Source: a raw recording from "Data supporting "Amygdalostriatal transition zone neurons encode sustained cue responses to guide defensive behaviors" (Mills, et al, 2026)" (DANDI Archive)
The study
The authors record from the amygdalostriatal transition zone (ASt), between the amygdala and the tail of the striatum, in freely moving mice. They ask how its Drd1a- or Drd2-expressing neurons represent threat and reward cues and how this relates to defensive behaviour.

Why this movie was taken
It is one trial of many (imaged trial 18 of 30), not chosen for what it shows. Male Drd1a-Cre mouse 6933 was trained on one tone paired with reward and another paired with shock. This is a shock-tone trial, filmed by one-photon head-mounted Miniscope with an unnamed calcium indicator that brightens when a neuron is active. Left: fluorescence, mostly out-of-focus glow. Right: local change from each pixel's baseline, smoothed, with diffuse background subtracted; active cells appear as bright spots, paired light and dark edges are residual motion. Clip 0 to 21.07 s, 159 frames (about 0.13 s each, 2 raw frames averaged), motion-corrected by the authors. Tone starts at 8.1 s (nominally 10 s); reward port 8.9 to 11.2 s. Body speed is highest around 17 to 18 s, with smaller peaks near 4 and 8 s. Shock or reward delivery is not logged. No spatial scale; the picture may be rotated or mirrored.

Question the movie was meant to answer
Does the activity of Drd1a-expressing ASt neurons change around the shock-predicting tone or the animal's movement, and if so in which cells, when and for how long?

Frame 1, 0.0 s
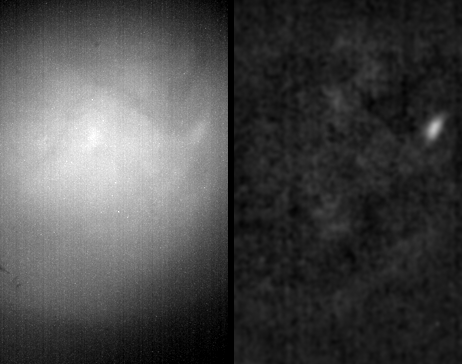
The cells filmed here are Drd1a-expressing neurons of the amygdalostriatal transition zone, where striatum-like tissue borders the amygdala. Most are probably GABAergic spiny projection neurons. In other striatal regions, such cells rest at very negative potentials and fire sparsely, when enough glutamatergic input from cortex, thalamus or amygdala converges on them. Dopamine acting on D1 receptors raises cAMP and tends to strengthen their response to that drive. Spikes open voltage-gated calcium channels, and the indicator reports the resulting calcium rise, which outlasts the spikes themselves. The trial asks whether a tone trained to predict shock, or the mouse's own movement, recruits these neurons, and which ones.

Eight seconds before the tone, the population is mostly quiet, with one clear exception: a single neuron near the field's margin is already well above its baseline, and a faint elongated glow marks the same place in the raw fluorescence. Its calcium must have risen before or as the clip began, so this tone cannot have caused it; ongoing network input, movement or an earlier event could have. The rest of the field shows only weak mottling, although sparse spiking or deep, out-of-focus cells could escape detection. The broad glow pools light from many cells and neuropil, so it does not show that they are firing together.

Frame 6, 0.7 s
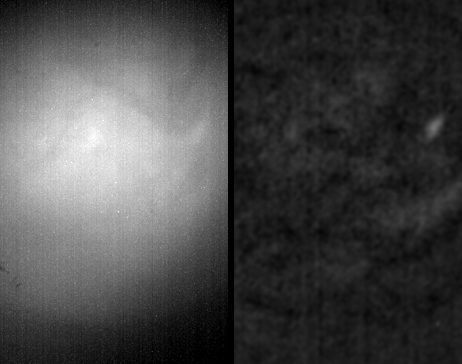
The active neuron is coming down from its calcium transient. Its signal fades steadily in place, to roughly half over 0.7 s, with no new upswing, so its firing has probably stopped or slowed sharply. The burst behind it therefore most likely came before the clip. The fading itself would reflect pumps and exchangers moving calcium out of the cytoplasm and into the endoplasmic reticulum, while calcium unbinds from the indicator. Both are slower than spiking, so the glow outlasts the neuron's output. Because the spot keeps its shape and position, a decline in calcium explains the change better than tissue displacement.

No other Drd1a neuron clearly joins in. A faint, broad patch mid-field comes and goes, and a weak curved band appears below the fading neuron by 0.7 s. The band is too diffuse and long for a single cell body; out-of-focus neuropil, blood-flow change or slight tissue movement could each produce it.

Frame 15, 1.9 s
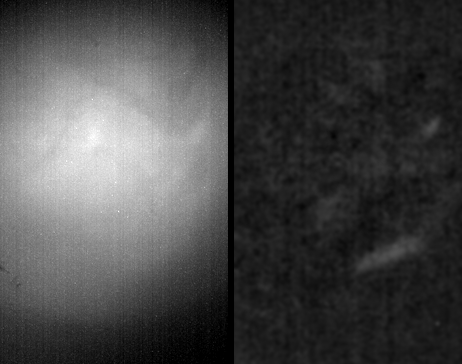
The marginal Drd1a neuron keeps clearing calcium, but more slowly than before. Its spot has shrunk to a faint remnant by about 1.6 s and then roughly holds, with no clear new rise. A slowing tail is what extrusion and indicator unbinding would give as calcium nears rest, although occasional spikes could also be holding it up.

The main change is in the band below it. The outer part, toward the margin, fades, while a narrower streak emerges further inward at about 1.1 s, persists, and is shorter, straighter and stronger by 1.9 s. It is several times longer than the active neuron's spot, so a single cell body is unlikely. A fluorescent process or strip of neuropil gaining calcium is possible. A blood vessel changing calibre is less supported, because the dark vessel-like lines in the raw fluorescence run elsewhere; a local focus change remains possible. No second neuron is clearly recruited, so pre-tone activity still looks sparse.

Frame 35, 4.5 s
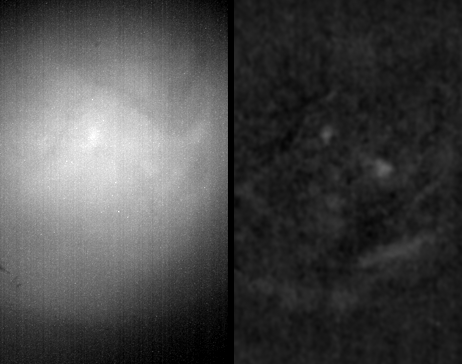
Two new spots suggest that different Drd1a neurons become active before the tone, as the first one finishes. The marginal neuron's remnant is essentially gone by about 3 s, so its calcium has returned to near baseline. A compact spot then emerges mid-field, faint at 3.6 s, clear at 4.1 s and stronger at 4.5 s. This growth in place over almost a second fits a calcium rise driven by continued spiking.

A smaller spot is distinct only at 4.5 s. It sits on the brightest point of the raw fluorescence, and is probably a neuron starting to fire, since the tissue as a whole barely shifts at this moment; one frame cannot yet establish it.

The mid-field rise falls near the small body-speed peak around 4 s, so movement-related input is possible, but one coincidence cannot establish it. The long streak strengthens until about 3 s, then weakens and broadens. This course is slower than that of the cell bodies, as out-of-focus neuropil or a slow focus change could give.

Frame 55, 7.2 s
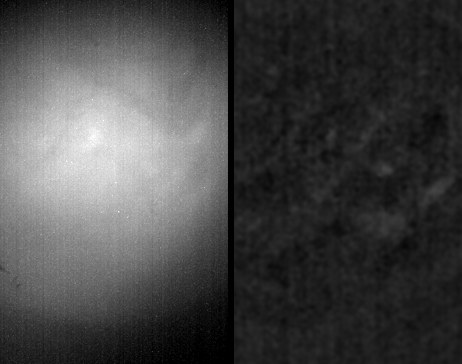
Two neighbouring Drd1a neurons near the brightest structure fire before the tone, while the mid-field neuron probably keeps firing at intervals. The small spot on the brightest structure rises first, at about 4.5 s. By 4.9 s a second, stronger source flares about a cell's width away, with a thin curved extension that brightens and fades in step with it. The raw fluorescence rises at the same place without a matching loss beside it, and the tissue barely shifts, so a calcium burst in a cell body and its process explains the flare better than displacement. The dark hollow beside it is mostly background subtraction. The flare halves in about 0.3 s, faster than the first neuron, suggesting a briefer burst, and the original spot then fades slowly, to a trace by 7.2 s.

The mid-field spot dims by about 5.2 s, recovers modestly by 6.3 to 6.8 s, then weakens at 7.2 s as calcium falls. This activity outlasts the speed peak near 4 s and precedes the tone.

The old streak disperses as another, nearer the margin, rises within about 0.3 s to a peak near 6.1 s and decays over more than a second. That fast rise and slow fall fit calcium in an elongated process better than a vessel. Pre-tone activity still looks sparse.

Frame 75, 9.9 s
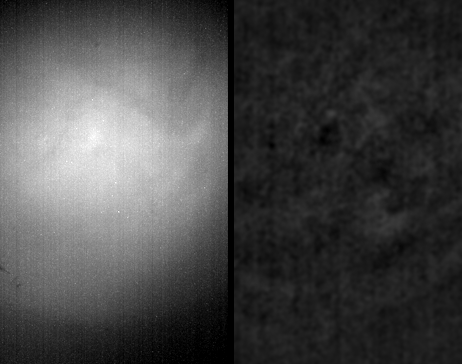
The tone begins, and no in-focus Drd1a neuron visibly answers it in the first 1.8 s. The only clearly active cell, mid-field, is going quiet instead: its spot weakens by 7.6 s, is barely visible at tone onset and is lost by 8.5 s. Because this decline started before the tone, calcium clearance after firing stopped explains it better than tone-driven inhibition. A weak or deep response, or a few isolated spikes, could still be missed.

The diffuse glow does rise slightly, by about 2%, from tone onset to about 9.2 s, with its clearest step at 8.9 s as the mouse enters the port, and sinks back by about 10 s. A broad, dim patch below mid-field follows the same course. Weak input to out-of-focus cells and neuropil, linked to the tone or to port entry, could cause this, but the glow rose by a similar amount at 4.9 s with no tone.

From about 9.6 s the neuron on the brightest structure sinks below its usual level and appears as a dark hollow by 9.9 s. Reduced firing in a neuron with ongoing activity is a likely explanation, since the tissue has barely shifted; a slow focus change is the alternative.

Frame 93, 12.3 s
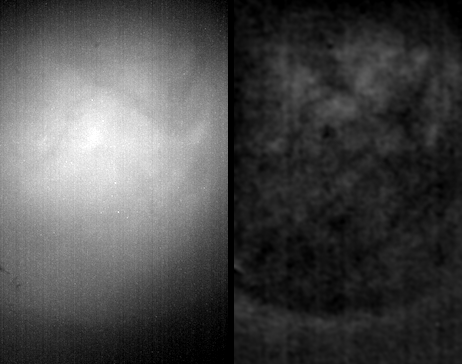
The Drd1a neuron on the brightest structure stays below its usual activity through most of the tone so far. Its dark hollow deepens in place from 9.9 s to about 12 s, as the raw fluorescence there slowly falls, across the port visit and beyond the port exit. A neuron that had been firing at intervals and now pauses, letting calcium drain below its earlier level, fits this gradual course. Less excitatory drive or local inhibition could produce it, as could a slow change of focus.

At 12.3 s the field brightens abruptly, about 4 s after tone onset and 1 s after port exit. The raw glow rises by about 8% of its brightness within one 0.13 s frame, most strongly toward one edge of the field, where the tissue is dim, and hardly at all on the opposite side. A light-dark edge at a fixed speck and an arc along the field margin appear with it, as the image jumps slightly. That smooth, lopsided pattern favours a jolt that changes focus or illumination over neurons firing. A brief shared response in neuropil cannot be excluded, but no compact new cell stands out.

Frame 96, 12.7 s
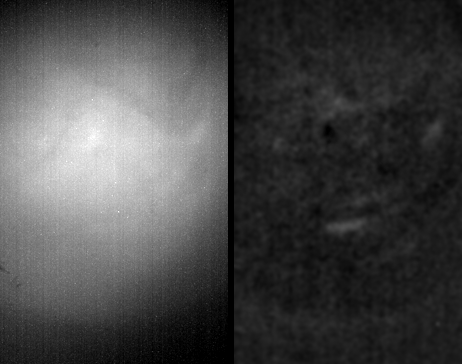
The widespread brightening collapses too quickly for ordinary calcium clearance. It is a plateau of three frames, strongest around 12.3 to 12.4 s, and most of it is lost in a single frame between 12.5 and 12.7 s. The first neuron needed about 0.7 s to lose half its signal, so brief focus shift, displacement or a change in light fits better than shared firing, although a brief neuropil response cannot be excluded.

One elongated spot near the margin outlasts this flash. It lies where the first neuron was active, so that Drd1a neuron may be beginning to fire again, but the rise is still weak.

As the glow falls, the dark hollow deepens again, so its partial filling was only added light and the neuron there remains below its usual level. A long, narrow streak appears below mid-field over about two frames. It does not lie on a dark vessel-like line, and its local brightening could be calcium in an elongated process; its timing just after the jolt leaves displacement possible.

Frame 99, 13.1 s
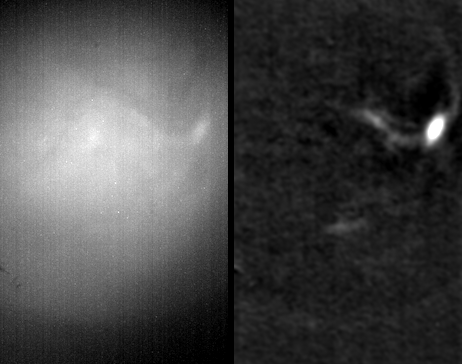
The marginal Drd1a neuron fires a strong burst, about 5 s after tone onset and nearly 2 s after port exit. The raw fluorescence at its place jumps within a single 0.13 s frame at about 13.1 s, to more than three times its level at the start of the clip, without drifting. That speed fits closely spaced spikes loading the cell with calcium faster than pumps can remove it. It is the same neuron that was fading at the start. Shock or movement could drive it, but neither can be assigned here.

A curved band brightens with the cell body, reaching inward along the edge of the brighter tissue. The raw fluorescence gains along it with no matching loss, so an active process or strip of neuropil is the likelier source. The image also jumps slightly, but a jump of similar size at 12.3 s made no such band. The dark area beside the cell is mostly background subtraction.

The neuron on the brightest structure begins to recover at the same moment: its dark hollow nearly fills by 13.1 s, consistent with renewed firing after its pause, although the jolt could contribute. The lower streak weakens.

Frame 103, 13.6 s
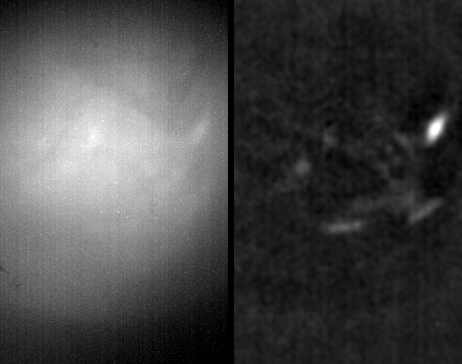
The marginal Drd1a neuron is already past its peak and clearing calcium, so its burst was brief. Its spot looks near maximal until about 13.5 s only because the display is saturated; the raw fluorescence falls steadily from 13.1 s and is down to half by 13.6 s. It is still the strongest signal in the field.

The curved band thins from 13.2 s and has broken into faint fragments by 13.6 s, while the cell body remains bright. Calcium clears faster from a thin process than from a cell body, because of its larger surface for its volume, so this separation is what an active process would give; a settling focus shift is the alternative.

The neuron on the brightest structure rises above its earlier level by about 13.3 s, then wavers, so its pause has ended. As the band fades, the lower streak brightens again and a second streak, with hazy glow beside it, emerges toward the margin at 13.3 to 13.5 s. Their shared timing could mean several processes receiving input together, or residual displacement. A round spot beside the brightest structure appears only at 13.6 s; it has a cell-like shape, but one frame cannot establish that another neuron is firing.

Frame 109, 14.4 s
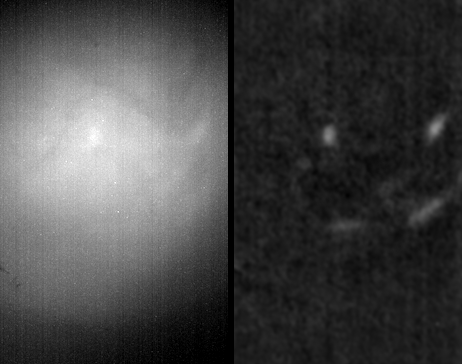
Two more Drd1a neurons become active in sequence as the marginal one keeps clearing calcium. The round spot beside the brightest structure strengthens at 13.7 s, holds to about 13.9 s, then fades in place to a trace by 14.4 s. That course over several frames fits a brief calcium transient in a cell.

The neuron on the brightest structure, which had been below its usual level until 13 s, rises from 13.7 s, peaks near 14.0 s and stays well up, while the raw fluorescence there brightens. Its spot is compact and keeps its place, so renewed firing after the pause is the best explanation, though a focus shift of this bright structure could still contribute.

The marginal neuron falls smoothly with no new upswing, to about a third of its 13.6 s raw signal, much like its first decline. Activity is therefore staggered across a few cells, about 6 s after tone onset and before the largest speed peak. The marginal streak dips, then strengthens again as the lower one fades, so the streaks do not simply share one displacement.

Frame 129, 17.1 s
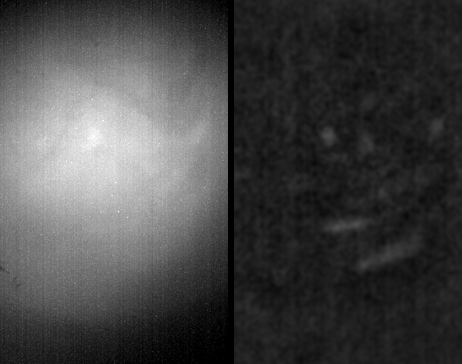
A Drd1a neuron next to the central one fires a brief, strong burst at 15.3 s. The flare sits about a cell's width from the central spot, in nearly the same place and with the same curved extension as at 4.9 s, so the same neuron and its process have probably fired twice. The raw fluorescence rises there within one frame, with no matching loss beside it and no shift of the tissue, then halves in about 0.2 to 0.3 s. The dark hollow beside it is mostly background subtraction. The central neuron itself weakens slowly before the flare and is close to its earlier level by about 16.5 s.

The marginal neuron finishes clearing calcium from its 13 s burst: its spot fades in place to a trace by 15.7 s and is lost by about 16.3 s. The round spot's remnant is gone by 14.8 s.

The lower streak brightens again at 16.8 s, and at 17.1 s, as body speed nears its peak, faint spots return at the central and marginal neurons. Weak shared input linked to movement could do this, and the tissue shows no clear displacement. No strong recruitment of cell bodies accompanies the running so far.

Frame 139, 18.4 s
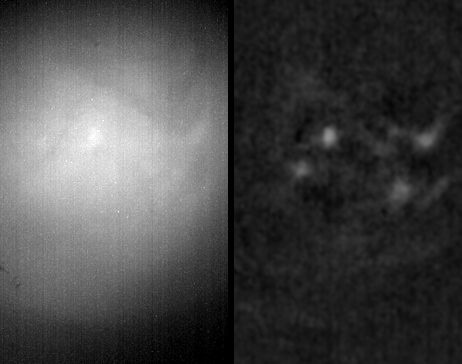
The central Drd1a neuron stays active through the 17 to 18 s speed peak, largely alone among cell bodies. Its spot strengthens by 17.3 s and holds its place for about a second while both streaks fade, so sustained firing is likely; nearby darkening leaves some focus shift possible. The marginal spot is lost by about 17.5 s, so the weak shared input at 17.1 s was brief.

At 18.4 s the central spot brightens slightly, and two round, cell-sized spots and a third near the margin appear faintly together. The signal is averaged over three frames, and the unsmoothed fluorescence at these three places has not yet risen, so their activity is only just about to begin. The diffuse glow, however, has started to climb, perhaps as input first reaches neuropil and deeper cells. The new marginal spot lies about a cell's width from the neuron that burst at 13.1 s and is tilted differently, while the other cells keep their places, so it is probably a different neuron.

A nominal 10 s tone would end near 18.1 s. Tone offset, a shock delivered then, or the running just before could each drive this start, but shock is unlogged.

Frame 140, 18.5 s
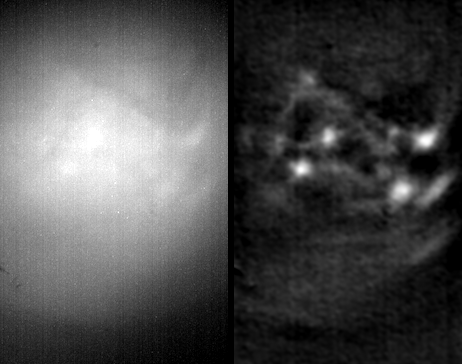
At least four Drd1a neurons receive strong shared input now, loading with calcium together. In one 0.13 s step, a marginal neuron and both round cells brighten sharply in place, and the raw fluorescence gains matching local glows. The central cell, active earlier, strengthens with them. Closely spaced spikes could drive such a rise. One round cell lies exactly where a weak transient appeared at 13.7 s, so it has probably fired twice in this trial. The marginal neuron is not the one that burst at 13.1 s but a neighbour about a cell's width away.

The broad glow jumps as well, probably from neuropil and deeper neurons receiving the same input. A mesh of faint ridges and a fainter spot beyond the dark hollow appear with it, the marginal streak strengthens where it did at 6.1 s, and a second streak emerges beyond it. The tissue does jolt, but by less than a twentieth of a cell's width, too little to create these spots; a focus change may still add to the ridges.

Tone offset, a shock delivered then, and the preceding movement are all plausible drives, but shock is unlogged.

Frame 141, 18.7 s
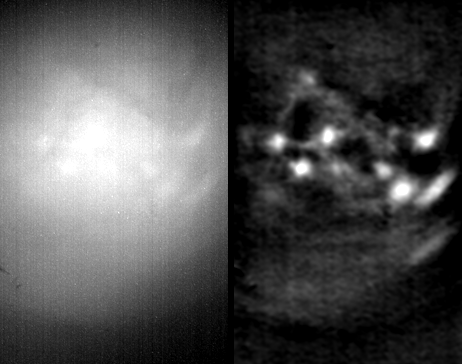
Shared excitation spreads to more Drd1a neurons, so that about six cells, and perhaps a seventh, now carry raised calcium together. The marginal and round cells that jumped at 18.5 s are already close to their peaks, without drifting. Two others, one beyond the dark hollow and one inward of the marginal group, were only faint smudges and now become compact spots with matching glows in the raw fluorescence. They had not risen in the unsmoothed signal one frame earlier, so their lag of at least 0.13 s is real and could mean later or weaker input. The inward cell sits exactly where the mid-field neuron was active before the tone, so it is probably that neuron firing again. The central cell keeps brightening, and a fainter spot farther out may be the seventh cell.

Separate rises at fixed points, at different times, fit spiking better than displacement, and this is the broadest cellular recruitment so far. The two marginal streaks also strengthen, perhaps as calcium rises in processes. The deeper dark areas beside bright cells may partly reflect background subtraction, not inhibition. Tone offset, unlogged shock and recent running remain inseparable as drives.

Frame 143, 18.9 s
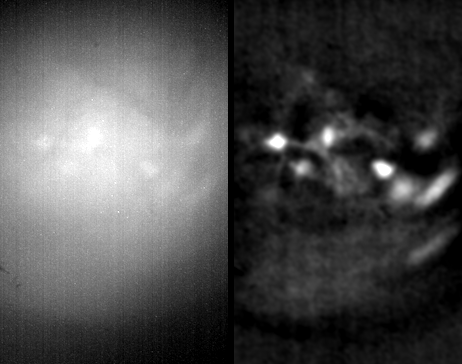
The shared Drd1a recruitment splits into early and late cells. The three neurons that jumped first, the marginal one and both round ones, have passed their peak and dim in place by 18.9 s, so their firing has probably slowed sharply. The two that joined later behave differently: the cell inward of the marginal group has climbed to a plateau, while the one beyond the dark hollow peaked at 18.8 s and has just begun to fall. The central cell roughly holds. The later peaks make later or longer spiking likelier than late detection alone.

The early spots stay put as they fade. The marginal one loses more than half of its raw signal in about 0.3 s, faster than its neighbour did after the 13.1 s burst, but at a pace like the neuron beside the central one at 15.3 s. A short burst can therefore explain it. The broad glow also halves in about 0.3 s, more gradually than the 12.4 s flash collapsed, as calcium clearance from neuropil would give. The small jolt at 18.5 s has largely reversed, yet the marginal streak stays strong, which favours calcium in a process over sustained displacement.

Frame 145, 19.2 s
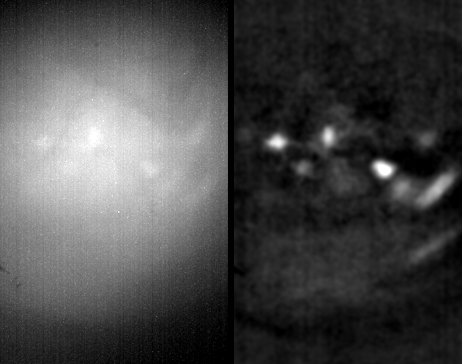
The shared Drd1a recruitment is ending cell by cell, and the neuron inward of the marginal group lasts longest. It remains near maximal in place at 19.2 s, and its raw glow, which is not saturated, also holds level, so continued spiking is the likeliest reason. Its partner beyond the dark hollow has passed its peak and narrows, while the central cell dims gradually. The two round cells fade steadily, and the marginal cell is down to a faint spot.

This staggered decay at fixed points favours separate calcium transients with different durations. The marginal cell's quick fall suggests that its burst was short; it is a neighbour of the neuron that burst at 13.1 s, so the two need not clear calcium at the same rate.

The mesh of ridges, including a thin line between the two late-fading cells, largely disappears while those cell bodies stay bright. Neuropil and thin processes clearing calcium faster than cell bodies could explain that; tissue settling may contribute. The nearer marginal streak dims slowly and smoothly as the outer one thins, a course like the calcium decay of the cells.

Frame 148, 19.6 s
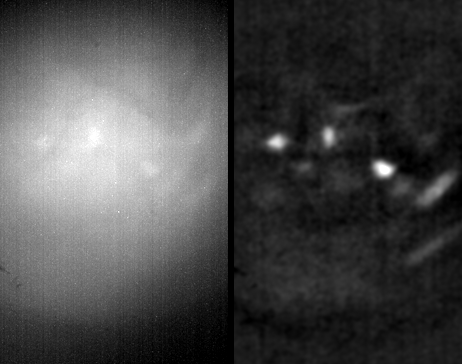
The shared Drd1a recruitment has narrowed to three neurons that still hold raised calcium. The cell inward of the marginal group stays near maximal in place, now for about 0.8 s, and its raw glow is equally flat. Calcium would already be falling if its firing had stopped, so this neuron is probably still spiking. Its partner beyond the dark hollow dims to about 19.5 s and then stops falling, turning slightly upward by 19.6 s, while the central cell dims gradually and also levels off. Both keep their places, so some firing probably continues in them.

The early cells sink to traces, while the hazy patch below the central cell also thins, so their calcium is approaching baseline. The dark area next to the brightest cell lightens as its neighbours fade, which supports background subtraction rather than inhibition.

A faint curved line appears above the central cell from about 19.2 s and both marginal streaks persist. A process holding calcium or a lasting focus change could produce the line, while the cell signals evolve separately.

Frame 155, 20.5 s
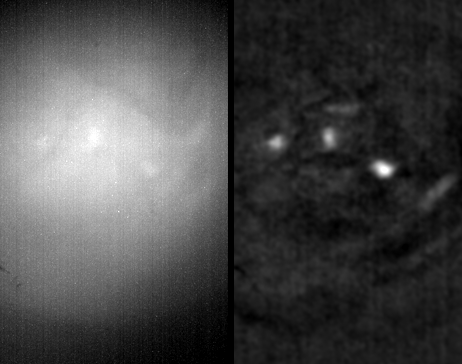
Three Drd1a neurons keep raised calcium about 2.4 s after the nominal tone end, and one of them fires again. The cell beyond the dark hollow brightens anew to a second peak near 19.7 s, in both the raw and the background-subtracted signal, before fading in place. The diffuse glow makes a small bump at the same moment, so a second, weaker wave of input is possible. The central cell holds level until about 19.9 s and then fades slowly.

The cell inward of the marginal group stays near maximal until about 20.4 s. Its raw glow, which is not saturated, barely declines over about 1.7 s. Its plateau is long compared with the first neuron's 0.7 s half-decay, so continued spiking is likely rather than slow clearance of a large load.

The early-recruited cells' traces vanish by about 20.0 s, completing their return toward baseline. Both marginal streaks also weaken, the outer one almost to nothing, while the brightest cell holds. The line above the central cell persists at a steady level, so a focus contribution to that cell remains possible.

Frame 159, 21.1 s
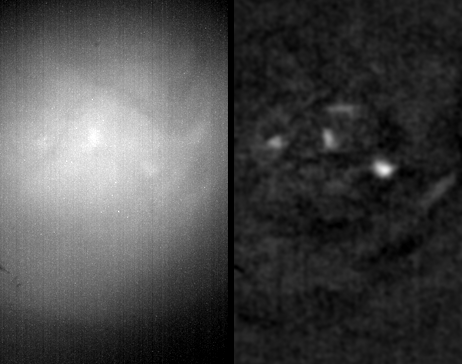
All three remaining Drd1a neurons are now clearing calcium, and no new cell joins before the clip ends. The cell inward of the marginal group leaves its plateau: its bright core shrinks in place from 20.7 s and its raw glow softens, by about a fifth at the end. Its firing has therefore probably slowed, although it remains the strongest signal, about 2.4 s after it appeared. The cell beyond the dark hollow keeps fading after its second peak, while the central cell narrows and dims only slightly. The marginal streak weakens too, but the line above the central cell grows a little, so a lasting focus change may prop up part of that cell's signal.

In this trial, no in-focus neuron clearly answered tone onset, and the central neuron sank below its usual level from about 1.5 s into the tone until about 13 s. Activity was sparse and staggered until six or seven cells rose together near 18.5 s, lasting from under 1 s to beyond the clip. Tone offset, unlogged shock and preceding movement could each explain that recruitment; one trial cannot separate them.

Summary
Drd1a-expressing ASt neurons are probably GABAergic projection cells that fire when enough excitatory input converges. The indicator reports calcium entering during spikes, and pumps then clear it more slowly. Before the tone, activity was sparse: a marginal neuron faded from 0 to 3 s, a mid-field neuron was active from about 3.6 to 8 s, and two neighbouring cells near the brightest structure fired around 4.9 s. No in-focus cell clearly answered tone onset at 8.1 s; the diffuse glow rose only about 2%, as the mouse entered the port. The central neuron sank below its usual level from about 9.6 to 13 s. A field-wide flash at 12.4 s was probably optical. The marginal neuron then burst at 13.1 s, followed by the central neuron, a round cell beside it, and a brief burst of the central cell's neighbour at 15.3 s. At 18.5 to 18.7 s six or seven cells rose nearly together with the diffuse glow. They separated on the way down: early cells faded by about 20 s, while three stayed raised to the end at 21.1 s. Small jolts accompanied the events at 12.3, 13.1 and 18.5 s but were far smaller than a cell.

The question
Partly. No clear cellular response to tone onset appears, although weak or deep responses could be missed (9.9 s). The central neuron's dip during the tone and port visit (12.3 s) may be a pause in firing, or a focus change. One marginal neuron was active before the tone and again about 5 s after its onset (0.0 and 13.1 s), so its activity is not specific to the tone. Six or seven cells were recruited near 18.5 s (18.7 s), lasting from under 1 s to more than 2.4 s (21.1 s). This followed the speed peak and nominal tone end, so movement, tone offset and unlogged shock cannot be separated here. In single trials from three other trained mice in this dataset, the glow also peaked within about 0.2 s of the nominal tone end, during a burst of running; two unpaired controls showed no comparable rise then. That favours the shock, or the reaction to it, over the tone's onset, but it remains an inference. Running alone is a weak explanation in this trial, because only the central cell body stayed active through the peak.

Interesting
1. Recruited neurons differed in timing and duration. Early cells rose in one frame and lost about half their signal within 0.5 s of peaking; the cell inward of the marginal group rose at least 0.13 s later and held a plateau for about 1.7 s, and the cell beyond the dark hollow fired a second time near 19.7 s. This could mean brief versus sustained input, or different excitability. Moderate confidence; align many trials to logged shocks and compare latency and decay per cell.

2. Some neurons in the late recruitment had fired before. The long-plateau cell sits exactly where the mid-field neuron was active before the tone, and one round cell where a transient occurred at 13.7 s. The late marginal cell, by contrast, lies about a cell's width from the neuron that burst at 13.1 s and is probably its neighbour. The ensemble thus mixes cells with and without earlier activity. Moderate to high confidence in the positions; source extraction across trials would test it.

3. Long streaks recur at fixed places, several with a fast rise and slow decay like the cells, and they do not follow the dark vessel-like lines. They are probably fluorescent processes or neuropil strips, though focus shifts or vessels are not excluded. Low to moderate confidence; test with two-photon imaging, a calcium-independent channel and a vascular dye.

